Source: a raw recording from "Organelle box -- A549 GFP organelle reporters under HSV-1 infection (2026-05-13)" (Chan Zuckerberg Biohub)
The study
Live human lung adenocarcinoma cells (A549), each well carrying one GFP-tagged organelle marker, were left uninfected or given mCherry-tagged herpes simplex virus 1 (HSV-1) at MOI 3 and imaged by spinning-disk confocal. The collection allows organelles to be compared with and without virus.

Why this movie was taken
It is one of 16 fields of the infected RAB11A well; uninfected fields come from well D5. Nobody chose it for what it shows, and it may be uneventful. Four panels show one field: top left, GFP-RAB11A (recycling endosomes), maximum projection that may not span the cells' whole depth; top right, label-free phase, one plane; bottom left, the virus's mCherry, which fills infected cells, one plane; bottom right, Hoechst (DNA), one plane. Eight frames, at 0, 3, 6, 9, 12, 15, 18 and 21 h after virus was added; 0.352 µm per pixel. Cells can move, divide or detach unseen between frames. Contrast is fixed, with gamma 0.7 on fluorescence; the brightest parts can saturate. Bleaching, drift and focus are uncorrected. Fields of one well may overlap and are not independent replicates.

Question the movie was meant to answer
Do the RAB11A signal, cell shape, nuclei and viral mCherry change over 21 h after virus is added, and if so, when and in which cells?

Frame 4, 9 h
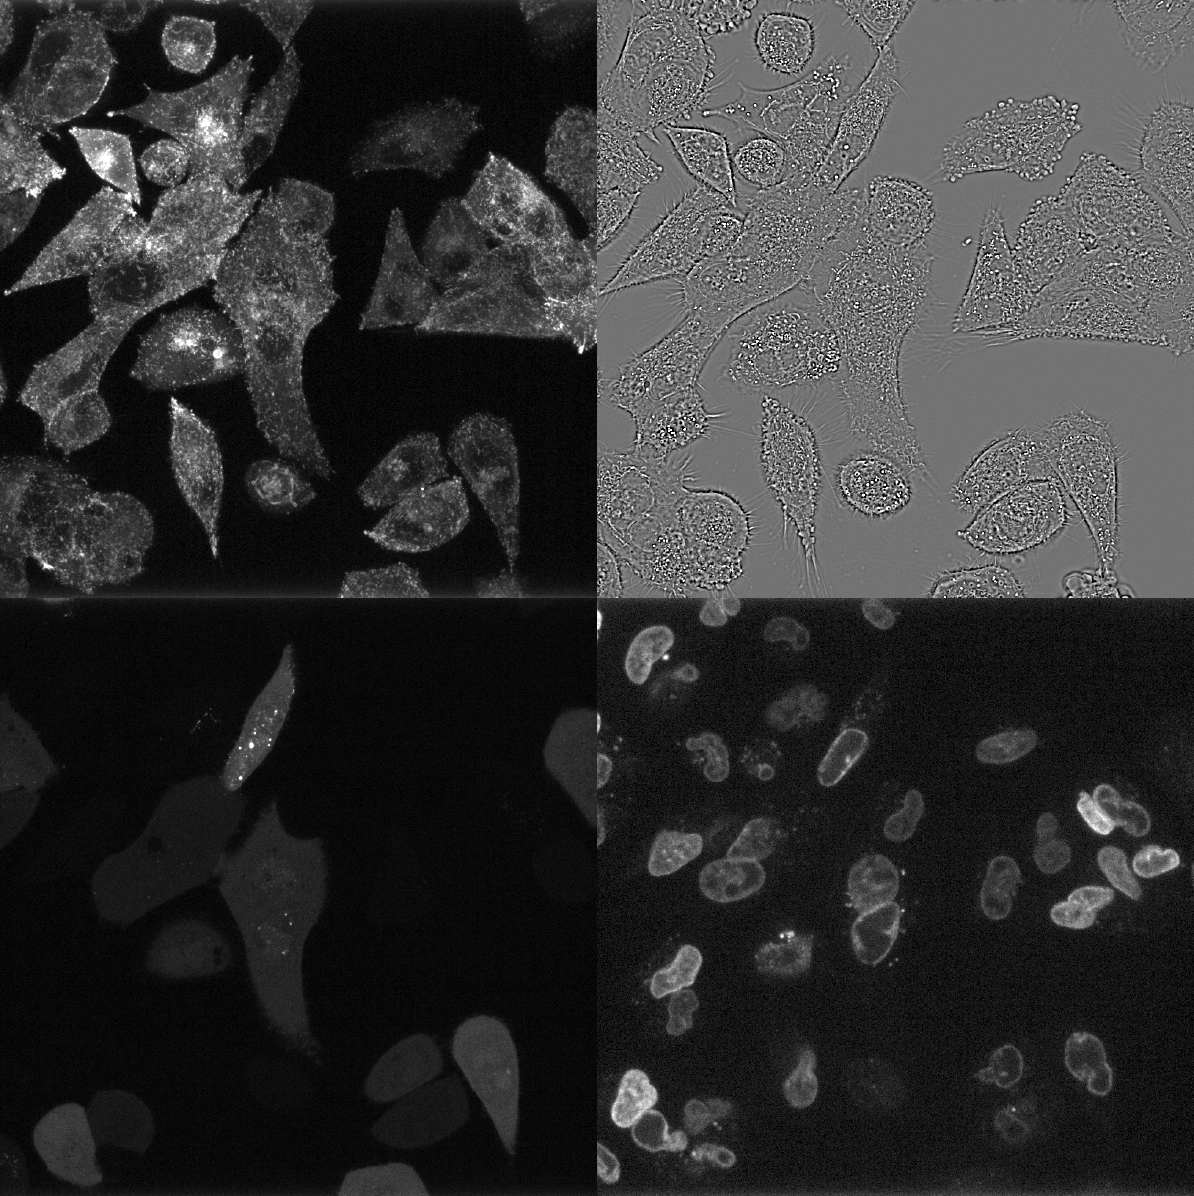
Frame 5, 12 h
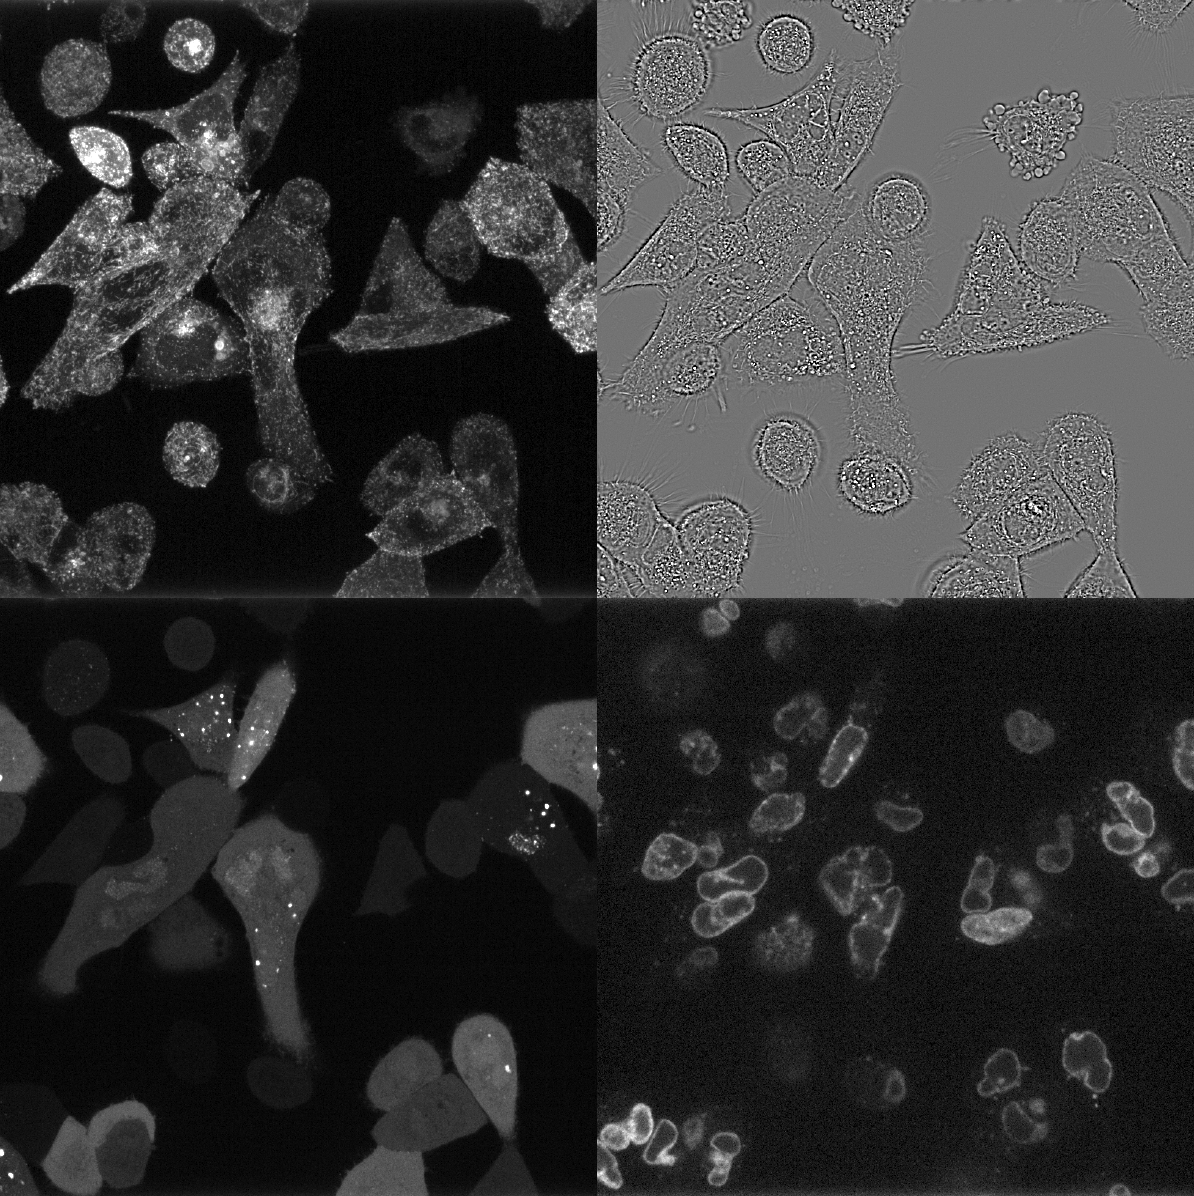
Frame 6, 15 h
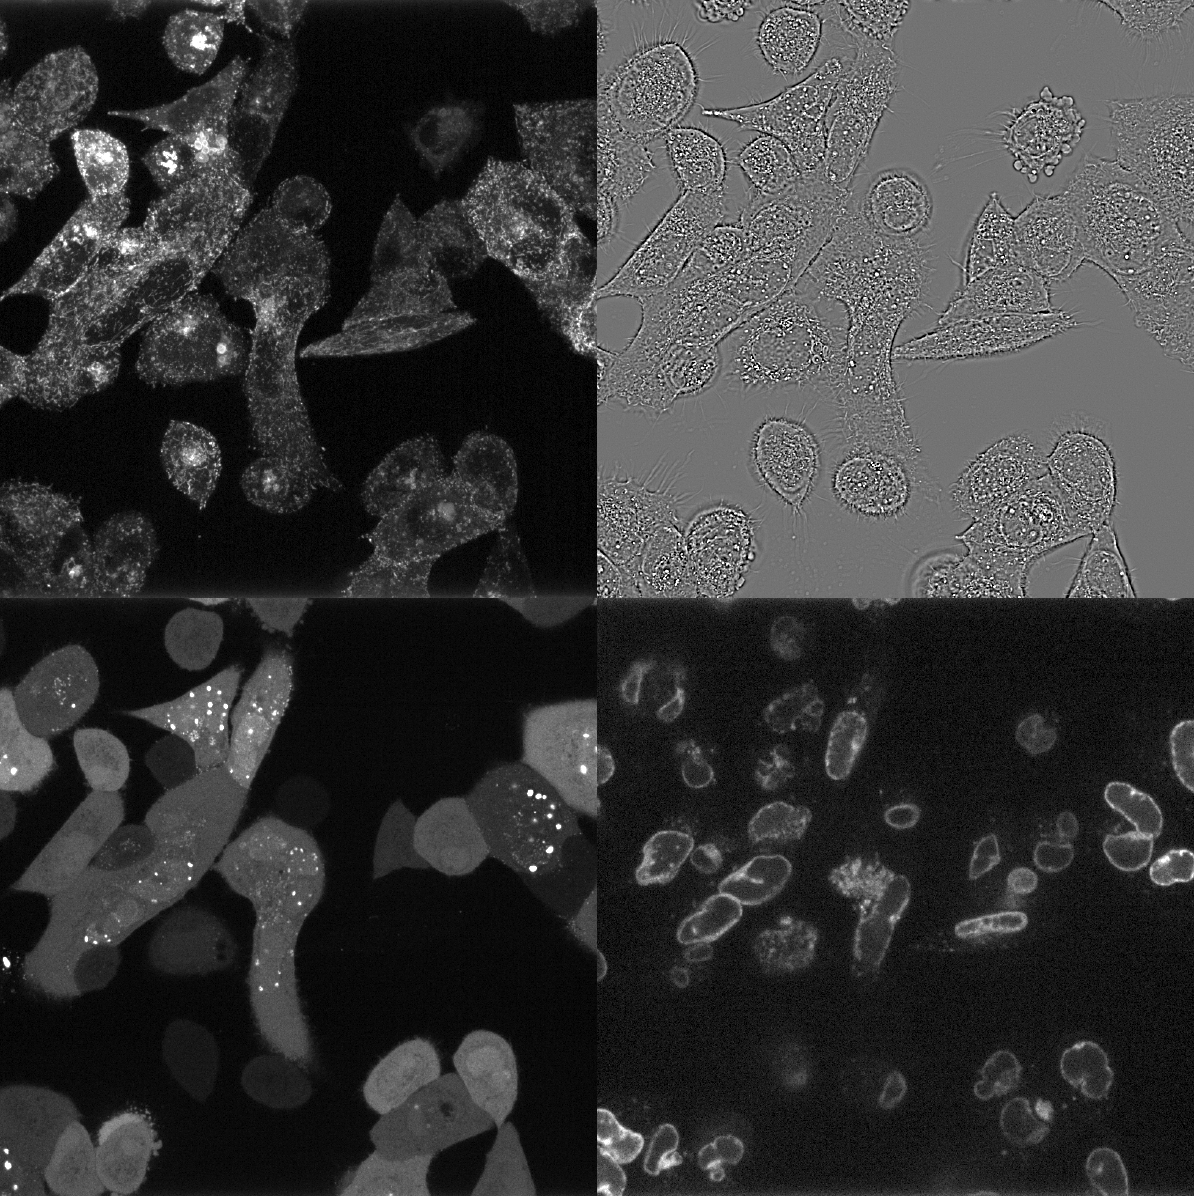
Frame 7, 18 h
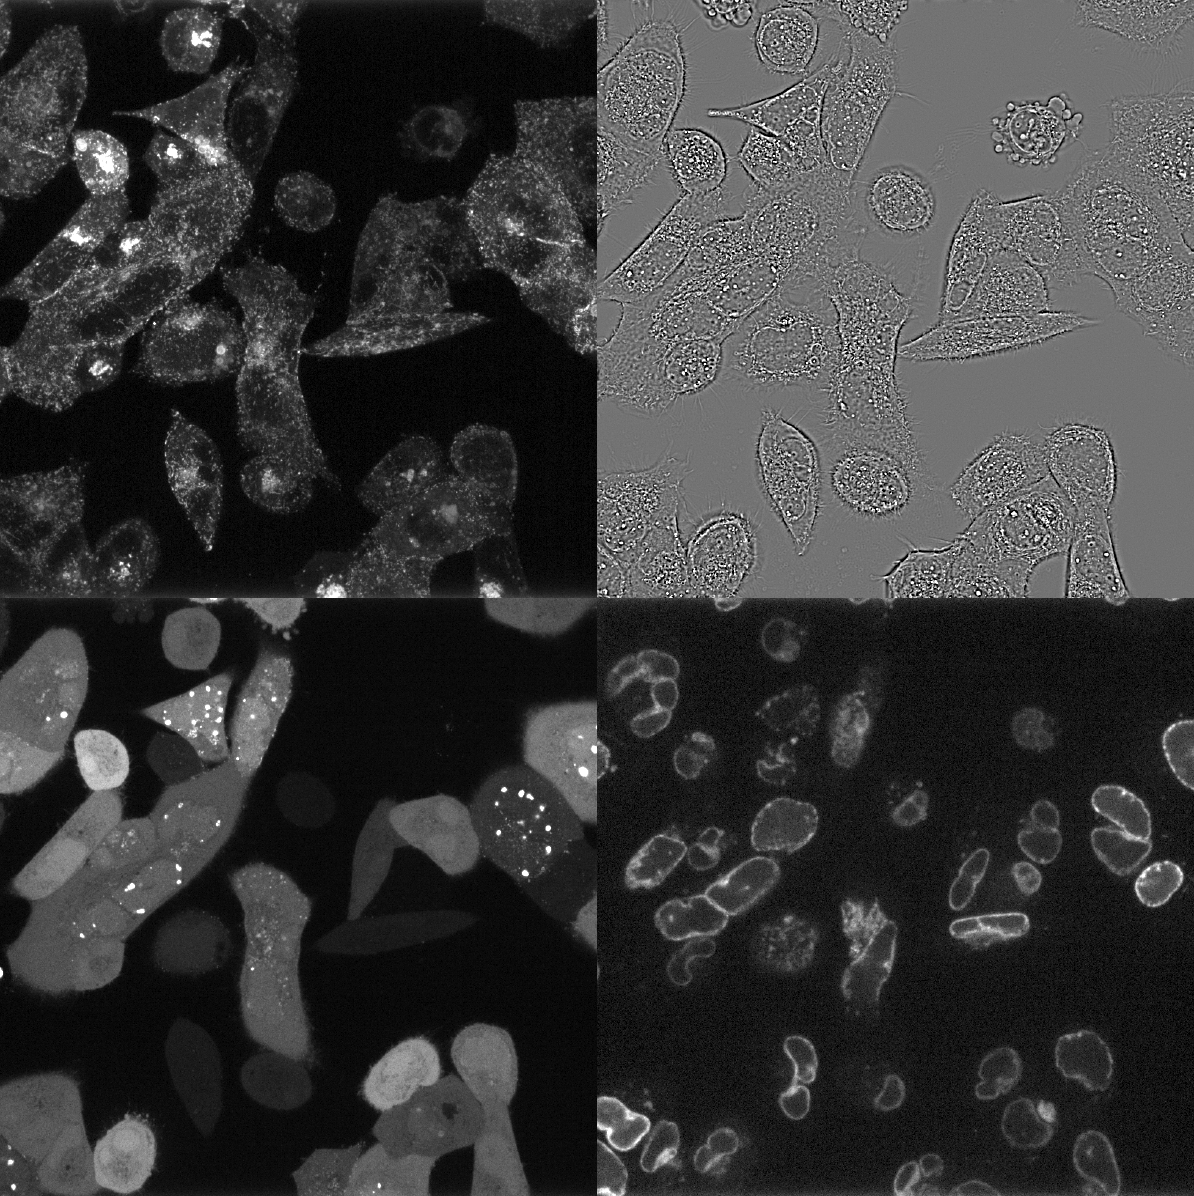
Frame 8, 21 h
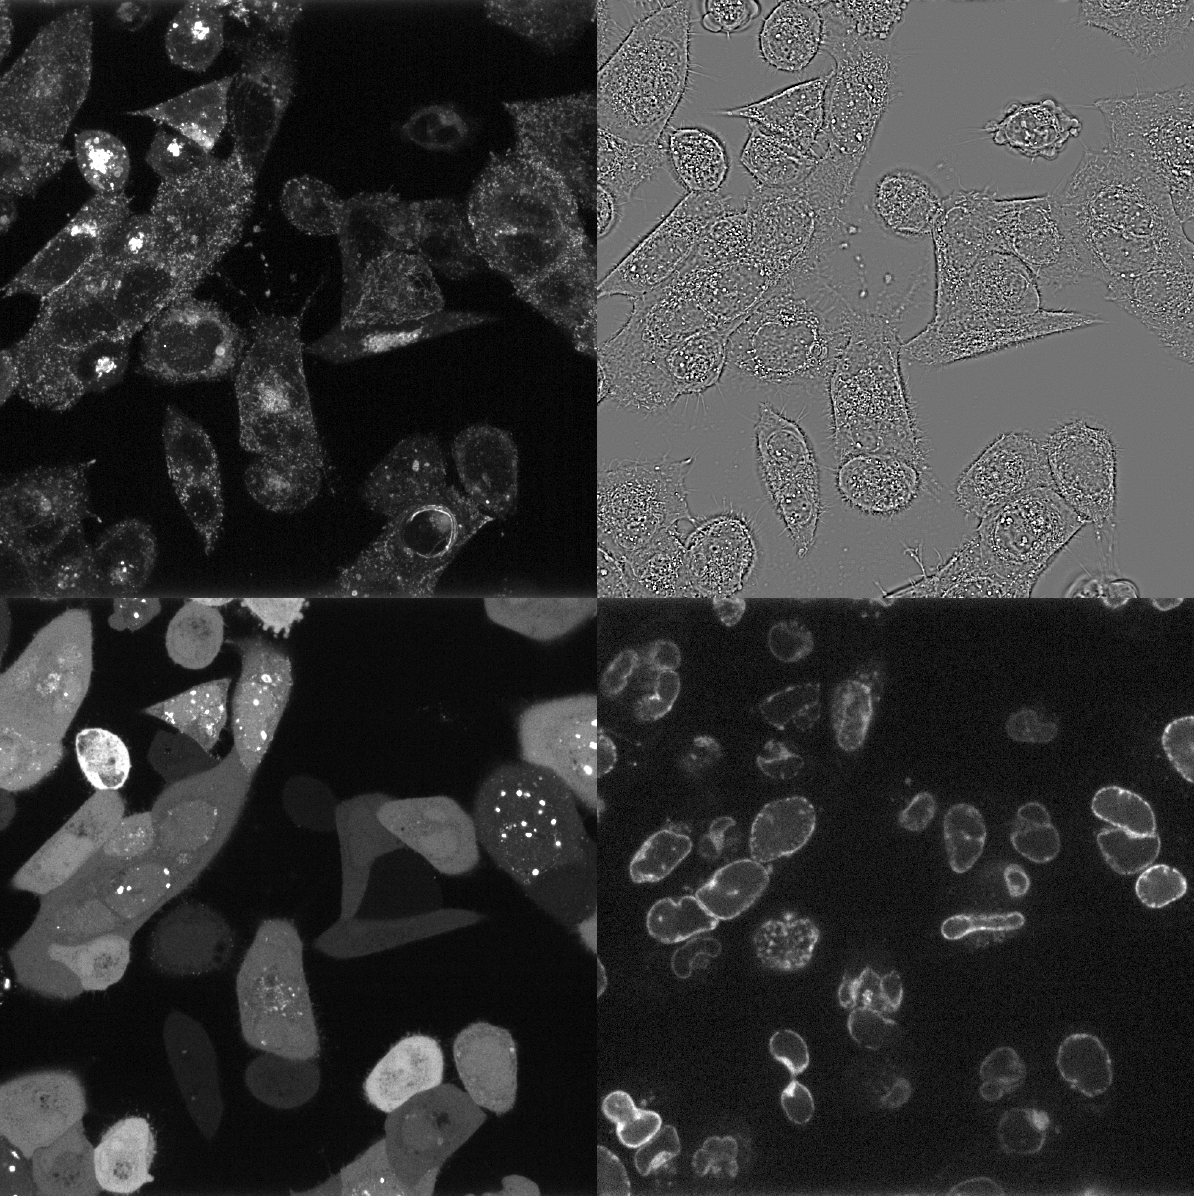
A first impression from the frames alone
RAB11A membranes form a sharp, nearly complete ring around what looks like the nucleus within one 3 h interval. Frames: at 18 h this cell holds diffuse signal and scattered RAB11A puncta. At 21 h a thin, bright, smooth ring surrounds a dark round interior, unlike the one-sided juxtanuclear clusters in other cells. The earlier note reads it as following the nuclear outline. Known: RAB11A membranes normally gather near the microtubule-organising centre, and HSV-1 modifies the nuclear envelope during capsid egress. Inference: recycling membrane may spread over the outer nuclear envelope, perhaps after loss of a single organising centre. It could instead coat one giant vacuole, especially as this cell was vacuolated earlier, or be cytoplasm squeezed against a nucleus. One frame only.

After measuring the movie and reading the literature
Recycling-membrane strands hoop one infected cell's nucleus
In one herpes-infected lung cell, between 18 and 21 h, a recycling-endosome marker went from scattered dots to a tight, incomplete hoop of fine parallel strands around the nucleus; what the strands lie on, and whether the virus causes it, were not tested.

What cannot be settled comes first. The movie has no filament label, so what the strands lie on is inferred; the hoop is in one cell at the last time point, so its persistence is unknown; and the counts (1 of about 92 infected nuclei at 21 h, 0 of 64 uninfected) cannot link it to the virus.

The hoop itself is real. A cell that shows viral mCherry from 9 h has scattered RAB11A dots and a cluster beside its nucleus at 18 h. At 21 h bright strands fit a circle of 8.35 µm radius to within a pixel and fill 27 of 36 sectors. Line coverage at this nucleus was 0.08-0.25 before and 0.83 then. Neither mCherry nor Hoechst has a matching peak and only five pixels saturate.

Enlarged, the first reader's smooth ring is two or three parallel strands with a free end, a gap and a thin crossing strand. It surrounds DNA, which excludes a giant vacuole. It loops around the nucleus together with a Hoechst-positive body, and departs from the nuclear rim outward in places and inward in others. This favours membrane laid along a bundle, probably microtubules, over a coat on the nuclear envelope. GFP is a maximum projection and Hoechst one plane, so strands at different heights may be merged into one hoop; projection would not make strands from dots.

Evidence against a specific virus effect is substantial. Uninfected D5_7 has fainter perinuclear arcs and one small nucleus with a nearly complete smooth rim. Short strands were denser in late infected frames (5.1-19.4 against 2.0-4.6 per 100,000 px), but strands of 10 µm or more were not clearly commoner (0-6 against 1-4 per frame), and image borders and cell contacts contaminate both measures. Two automatic ring scores each tied the target with another infected cell; uniqueness rests on unblinded viewing of all frames.

The dataset has no paper. The nearest opened result is microtubule bundles around the nucleus with RING-deleted ICP0 virus, while wild-type virus disperses microtubules, which argues partly against my reading. Recycling tubules in infected CHMP4C-depleted cells and RAB11 carriers on microtubules make the parts familiar. What is left as new is a RAB11A hoop, seen once. The original GFP stacks would settle its geometry, and tubulin, vimentin and lamin labels its track.

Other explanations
1. Long RAB11 tubules curved round the nucleus without a filament bundle, about 14%. For: RAB11 tubules over 5 µm are known (PMC11980590). Against: parallel strands in one hoop; not separable here.
2. Strands on vimentin, keratin or actin, about 11%. For: cage-like shape. Not separable without a co-stain.
3. RAB11A spread over the outer nuclear envelope (first reader), about 10%. For: close to the nucleus along the lower side. Against: separate strands, free end, crossing strand, 4 px inside the Hoechst rim at 220 degrees and outside the Hoechst body at upper right. Hoechst is one plane and GFP a projection, so these offsets weigh less than the strands do.
4. Artefact, about 4%. Projection can merge strands at different heights into one ring and cannot create bright strands from dots; bleed-through and saturation are excluded.
5. Coated giant vacuole, about 2%. Against: the interior contains the nucleus.
6. Cytoplasm squeezed against the nucleus, about 2%. Against: no mCherry ring.
7. Coiled primary cilium, about 1%. Against: parallel strands, about 34 µm of skeleton.
8. Unlisted cause, about 1%.
Separate question: infection-independent rare event. Not excluded; counts do not distinguish it.

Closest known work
Nearest: PMC2882321 (opened at search terms). Same: linear bundles circumscribing the nucleus in HSV-1 infection. Differs: tubulin and ICP0 rather than RAB11A, RING-deleted virus, Vero, 4 h after cycloheximide release; wild-type virus dispersed microtubules. Left as new: a RAB11A hoop in a late-infected A549 cell, seen once.
PMC8262985 (opened at search terms): transferrin-receptor recycling tubules from the MTOC in about 25% of HSV-1-infected HeLa cells depleted of CHMP4C. Same: tubulated recycling membrane in infection. Differs: depletion, outward tubules, no ring.
PMC11980590 (opened): RAB11 and RAB8 on long tubular membranes, with RAB11a there after cytochalasin D. No virus, no ring.
PMC9262236 (opened): RSV particles and RAB11 carriers on microtubules, HEp-2 and A549. No ring.
PMC7503644 (opened): review of HSV-1 envelopment; passages seen describe no RAB11 ring.
PMC11853475 (opening only): recycling membrane reorganised in cytomegalovirus infection; not a strand hoop.

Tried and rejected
Ring detector 1 (1,254 nucleus-frames): target 0.83, tied with C5_2 frame 4 (112,157), which by eye is the edge of a narrow cell. At a cut of 0.5: infected 15 h or later 5 of 272, infected 9-12 h 14 of 194, all control 2 of 468. The infected hits are mostly cell edges; the two control hits are D5_7 frame 2 near (52,133), a smooth rim, and near (131,105), visible arcs. It cannot give a frequency.
Ring detector 2, made to drop borders with background: target 0.42, tied with C5_9 frame 2 (393,167), then 0.38 in C5_9 frame 3; best control 0.29. It does not single out the target, and by eye the tied frame shows a crowded bright cell group, not a strand hoop. Uniqueness therefore rests on my unblinded viewing of all frames.
Automatic nucleus segmentation failed at frame 8 in a check (bright Hoechst body); hand-centred profiles and the circle fit replaced it. A check crashed.

